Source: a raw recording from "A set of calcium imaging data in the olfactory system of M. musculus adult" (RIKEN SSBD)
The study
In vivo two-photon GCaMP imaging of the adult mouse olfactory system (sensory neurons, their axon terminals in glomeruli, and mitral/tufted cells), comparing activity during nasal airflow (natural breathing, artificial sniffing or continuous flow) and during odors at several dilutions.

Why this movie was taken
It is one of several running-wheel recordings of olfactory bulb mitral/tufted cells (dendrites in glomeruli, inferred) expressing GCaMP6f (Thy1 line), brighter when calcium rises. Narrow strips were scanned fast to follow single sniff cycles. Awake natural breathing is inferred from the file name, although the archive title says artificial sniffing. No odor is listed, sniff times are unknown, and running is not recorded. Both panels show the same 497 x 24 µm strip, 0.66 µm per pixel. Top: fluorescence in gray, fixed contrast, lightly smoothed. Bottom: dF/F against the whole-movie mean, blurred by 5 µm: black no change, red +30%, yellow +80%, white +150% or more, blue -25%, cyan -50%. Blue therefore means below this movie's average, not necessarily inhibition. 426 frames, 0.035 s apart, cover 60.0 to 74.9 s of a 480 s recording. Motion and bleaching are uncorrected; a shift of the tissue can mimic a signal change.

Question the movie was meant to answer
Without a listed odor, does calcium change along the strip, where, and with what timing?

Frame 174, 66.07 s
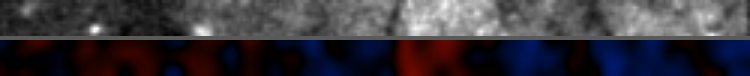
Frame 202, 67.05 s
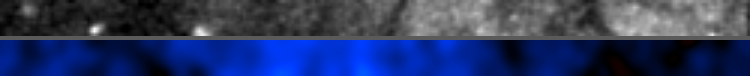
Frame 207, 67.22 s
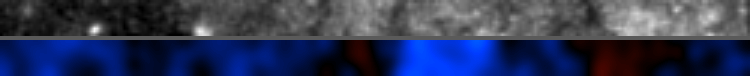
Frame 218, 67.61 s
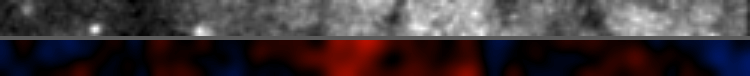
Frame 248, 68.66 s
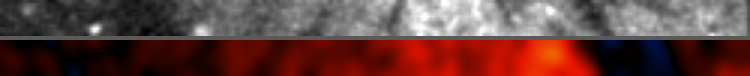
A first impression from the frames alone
One patch recovers on the first beat and its neighbour only on the second. Seen: both patches sink to just over 30% below average. The dim-end-side patch then climbs at 67.22, 67.40 and 67.57 s, while the bright patch stays about 30% low through 67.33 s and jumps at the second beat. At 67.22 s the border between them is sharp. Inference: a whole-beat lag suggests a threshold, synaptic facilitation or release from local inhibition, not a simple latency difference. At 73.0 s the lag is only about one frame, so the rule is not fixed.

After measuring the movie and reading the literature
Neighbouring smell-bulb patch sits out one presumed breath
After one brief lull in a mouse smelling no listed odor, one olfactory bulb patch brightened on the first breath-like beat while its neighbour waited for the next, but this beat delay appeared in only two of four deep lulls and the neighbour missed beats at other times too, so no recovery rule is shown.

What could not be tested comes first. There is no airflow trace, only 15 of 480 s, no intervention, and the probable source paper was unreadable. 'Sniff' and 'glomerulus' are inferences, and no mechanism was tested.

The strip shows mitral/tufted calcium in an awake mouse with no listed odor. Part of it pulses together at about 5.7 Hz, a plausible sniffing rate. Two neighbouring patches meet at a dark gap.

The reported event is real, once. The dim-side patch A rises from -0.44 to 0.00 around frame 206. Bright patch B stays between -0.35 and -0.41 through frame 210, then climbs from 211 and again at 217. The first step is about +0.4 beside the gap and +0.01 to +0.02 across it; the second is similar on both sides. Per-frame noise is 0.02 to 0.03, patch halves agree, in-plane shift is under 1 um, and no frames repeat. The signal is seen in gray pixels, so colour scaling and the whole-movie mean did not make it. Axial movement was not measured. The excerpt does limit how general it can be.

The proposed rule does not hold in this sample. In four deep lows B recovered within one frame of A twice, about one beat late once and about two beats late once. B was about equally deep in prompt and delayed cases. Matching beats for B's low level, B stepped on 2 of 3 first beats after a pause and 4 of 7 others (p = 1.0). Failing to step while low is therefore not special to the first beat.

Some measurements leave room for the rule. Ten beats give little power. B never led A in the four lows. B's steps are larger when B is low (r = -0.34) and on second than first beats (0.149 versus 0.102). The step criterion is met by shifted traces 42% of the time against 49% for real beats, so the individual counts are noisy. B's coupling to the beat is real but weak.

In three other running-wheel movies, 20 to 23% of bin-pair lows recover 0.14 s or more apart, against 4 to 10% from measurement noise. Time-shifted traces give 30 to 61%, so recovery is staggered yet more synchronous than chance. Pairs are not independent.

The nearest paper opened, PMC8059884, reports glomerulus-specific facilitating, adapting and suppressive signals over successive inhalations, mostly with odor. PMC7378796 shows sniff-locking without odor. What remains new is a single-beat example.

I conclude: observation confirmed; threshold, facilitation or disinhibition not supported. Heterogeneous, variable sniff coupling is enough. Aligning all lows in 480 s to airflow would settle it.

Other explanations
1. Recovery-specific threshold, facilitation or release from inhibition in B (about 8%). For: sharp skip, second-beat mean step larger than first. Against: prompt recovery in 2 of 4 lows of similar depth; B skips non-first beats too. Inhibition block and airflow cannot be tested here.
2. A first sniff that recruits only some patches, by strength or air content: not separable from the best explanation without airflow, so not scored separately. Against a simply weak first sniff: A's first step is its largest of the three; for variation in strength: A also recovered weakly in the frame-297 low.
3. A first-beat response in B hidden by continuing calcium decay (about 6%). For: a +0.05 bump at frame 207. Against: B is flat for five frames at the lowest level it reaches.
4. Simple fixed latency (about 3%): A-B derivative peak is 0-1 frame, not 5-8.
5. Out-of-plane movement, splicing, averaging or display (about 5% together): in-plane shift under 1 um, no duplicate frames, seen in gray pixels and in both halves of each patch. Axial movement was not measured; a sharp step on one side of the gap argues against it.
6. Pixel noise making the steps (<1%): halves agree.

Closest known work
Nearest: PMC8059884 (passages read): successive inhalations give facilitating, adapting or suppressive glutamate and calcium signals that differ between glomeruli, and spontaneous transients occur without odor. Same: glomerulus-specific change from one inhalation to the next. Different: mostly odor-evoked; no pause in breathing and no neighbours compared beat by beat in the passages read.
PMC7378796 (passages read): sniff-locked GCaMP6f signals without odor, awake and anesthetized, variable locking; averaged over sniffs.
PMC3610170 (passages read): awake mitral/tufted signals rise with rapid sniffing of clean air and sum across sniffs; wide-field, no single-beat comparison.
PMC6597857 (passages read): diverse inhalation-linked latency and duration under artificial inhalation; clean-air responses rare.
Iwata et al. 2017: not openable.
Left as new: only the single-beat example of one patch silent beside a responding one; I did not find that plotted.

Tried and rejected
Step counts over all beats (first 3/9, second 4/8, other 26/52, p=0.48) look decisive but are weak, because shifted traces reach 0.42; replaced by the matched-level comparison in a check. Step rate with P-only beats is clearer (0.55 versus 0.42 +/- 0.05), so B coupling is real but small. 'B steps without any beat' is rare (3 of 24 large B steps), but beats are frequent enough that this is not a strong test. Linear prediction of B from lagged A and P explains 60%; event residuals reach -0.17 against SD 0.11, so B is low but not outlying. First scan of other movies was biased to its reference bin and cut off; replaced by symmetric half-recoveries with noise and shift controls. Pause length before frame 206 depends on the detector: 21 frames for A+P, but 9 for A alone because of a small A step at frame 197.

